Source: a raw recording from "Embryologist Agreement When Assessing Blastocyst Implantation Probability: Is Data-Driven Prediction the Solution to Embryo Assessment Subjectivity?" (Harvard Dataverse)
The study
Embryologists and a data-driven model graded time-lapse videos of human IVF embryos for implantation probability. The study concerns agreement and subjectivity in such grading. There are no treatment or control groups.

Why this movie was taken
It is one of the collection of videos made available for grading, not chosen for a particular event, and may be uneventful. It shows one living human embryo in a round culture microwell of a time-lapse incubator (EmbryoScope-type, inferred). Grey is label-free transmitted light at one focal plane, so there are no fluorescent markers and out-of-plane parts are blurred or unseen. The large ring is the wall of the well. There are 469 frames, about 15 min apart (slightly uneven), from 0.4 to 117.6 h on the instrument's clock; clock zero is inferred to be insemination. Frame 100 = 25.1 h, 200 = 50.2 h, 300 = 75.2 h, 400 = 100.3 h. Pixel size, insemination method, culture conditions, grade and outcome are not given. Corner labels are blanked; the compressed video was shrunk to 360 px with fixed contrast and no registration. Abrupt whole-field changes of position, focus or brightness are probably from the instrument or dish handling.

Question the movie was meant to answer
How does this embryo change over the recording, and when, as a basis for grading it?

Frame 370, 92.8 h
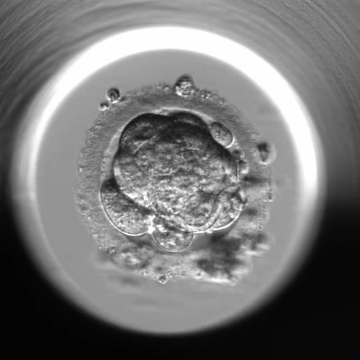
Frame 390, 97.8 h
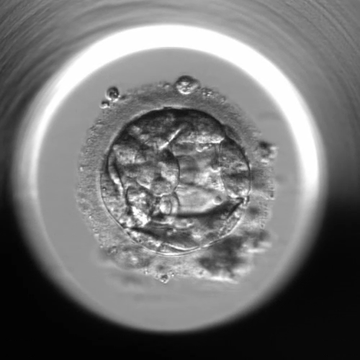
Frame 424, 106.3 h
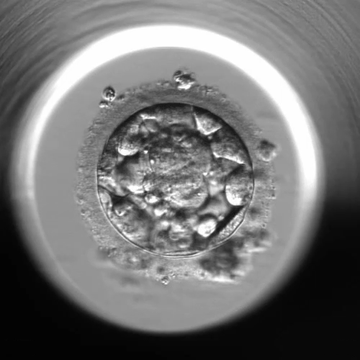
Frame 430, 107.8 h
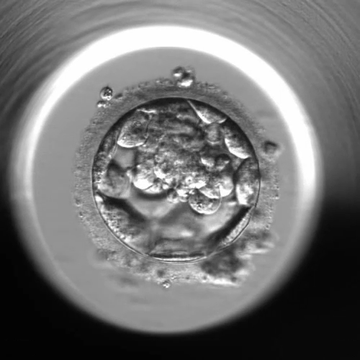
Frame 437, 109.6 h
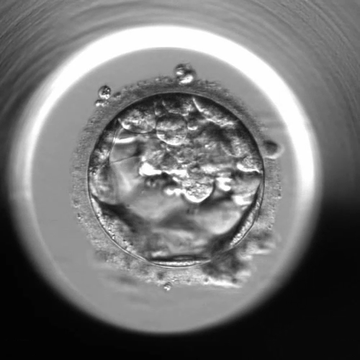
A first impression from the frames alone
Cells excluded at compaction appear to spread over the morula and become the wall opposite the inner mass. Seen: rounded cells bulge outside the mass at 90.8-92.8 h, flatten to crescents by about 94.3 h before a cavity is visible, and crescent-shaped wall cells occupy the same sector at 97.8, 100.8 and 104.1 h. The first large space opens next to that sector, and the inner mass finally lies on the far side. Established: partial compaction is usually read as permanent exclusion and tends to accompany poorer outcomes. Inference: these cells may instead have wetted the morula late, entered the trophectoderm as outer cells, and even biased where the cavity opened. That would make exclusion a reversible delay here. The match is by position only, across 15 min steps with overlap.

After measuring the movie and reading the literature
Bulging morula cells settle back into the embryo
In one human embryo, three cells bulging from one side of the compacting ball became flush with it over about five hours, and wall cells later lined that side, but whether these were the same cells was not proven and nothing shows that they decided where the cavity formed.

Missing first: the decisive tests, tracking in all focal planes, lineage labels and angular statistics over many embryos, could not be run. One test that could, cavity side in other movies, was split.

As a human embryo compacts, some cells may stay outside the ball, and partial compaction goes with poorer blastocysts. The first reader proposed that such cells here were only delayed, spread over the morula, became its wall, and perhaps set where the cavity opened.

Seen: in one embryo, three of three bulging cells on the lower flank lose their separate outline between 92.8 and about 98 h. The cleft between B and C rises from radius 51 to 69 pixels, about two thirds of it before the first clear cavity patch at frames 386-388. B widens from 49 to about 80 degrees and thins from 23 to 9 pixels. A and C do not widen, and thickness varies: A rises before falling, and C goes 30, 20, 26, 20. Spreading is thus shown for one of three cells, and later thinning may be passive flattening by the growing cavity. These are unblinded hand readings.

Inferred: that these cells joined the wall. Wall cells fill the sector afterwards and no discarded cell is seen outside, but none of the three could be traced past frames 393-403. C also moved and faded at 377-380.

Could the recording produce it? Zona drift is at most 1.8 pixels. But this is one optical plane, so a cell tilting or leaving focus can look thinner, and a neighbour can take its place. That is most serious for C.

Not supported: a role in cavity site. The first clear space lies on the right, nearest A, while core cells rest against C until about frame 409. The inner mass is left, then central, then at the top, so its final place follows rearrangement.

Of three other movies, CXTQ_1463 shows a late cell flattening into a cap with the cavity beneath it, while another cell stays outside for longer. In DWCV_908 a granular cell remains distinct and the cavity opens on the far side. PJSJ_718 cannot be judged.

Rejoining is ordinary and published: PMC9883889 defines re-compaction as reintegration of blastomeres and reports it in 168 of 281 morulae. What is left as new is one detailed example with an inferred wall fate. Earlier frames (353-361) do not settle whether the cells were late or briefly decompacted. The source paper was not found; its record does not mention this.

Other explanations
1. Asynchronously compacting outer cells that were never excluded. For: flank less rounded at 353-361. Against: deep clefts at 370-372. ~45%, a version of the best explanation.
2. Decompaction then re-compaction (PMC9883889). For: same frames. Against: earlier integration uncertain. ~35%, likewise a version of it.
3. Cells slide or rotate out of the focal plane and others form the crescents. For: C shifts, narrows, and fades from the left margin around 377-380 before a clear lens at 382-384. Against: continuous contours for A and B; bright granules in the B-C cleft at 371-386. ~15% for C, ~7% for A and B.
4. Passive flattening against the zona by the expanding cavity. For: much of the thinning follows 384, and 2 of 3 do not widen. Against: two thirds of the cleft closing precedes visible fluid. ~25% as the main cause of thinning; compatible with rejoining. Hidden fluid in other planes is untested.
5. Later death or extrusion. A granular lower-left wall cell bulges inward at 462-469, dividing or dying; descent from C unproven. ~10%.
6. Drift artefact: <3%.
Percentages overlap and do not sum to 100.

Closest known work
PMC9883889 (opened in part): nearest. Defines re-compaction as 'the reintegration of these blastomere(s) into the morula'; 168 of 281 morulae (59.8%) decompacted and re-compacted. Same: separation of blastomeres can be reversible. Differs: episodes are counted; the passages read do not follow reintegrated cells into the wall or relate them to cavity side. Left as new: one embryo's frame-by-frame example, with wall fate inferred.
PMC10772106 (passages opened): excluded and extruded classes in 835 blastocysts, discussed as self-correction; rejoining not described there.
PMC13124717 (passages opened): full versus partial compaction and live birth; rejoining not described there.
PMC7561472 (abstract opening only): blastomere geometry and YAP in mouse and human.
PMC6955590 (abstract opening only): compaction timing.

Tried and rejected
Tests the claim needs and that could not be run: cell tracking in all focal planes (one plane deposited here); lineage or polarity labels; angular association across the 143 recordings (only three others available); blinded repeat of the hand readings (no calls left). 
Failed measures: local-contrast cavity detector gave scattered patches, so cavity onset is by eye; smooth-gap fraction stayed near zero even at 370-372 where clefts are visible, so it fails its positive case. Tracing A, B, C to 424 failed at ~393-403. Linking the granular cell at 462-469 to C failed. Searches for excluded cells joining trophectoderm and for compaction mechanics returned no such lineage; open papers only.
Changed on rechecking: my first version said three cells flatten within four hours and did not report that A and C fail to widen, or the non-monotonic readings.

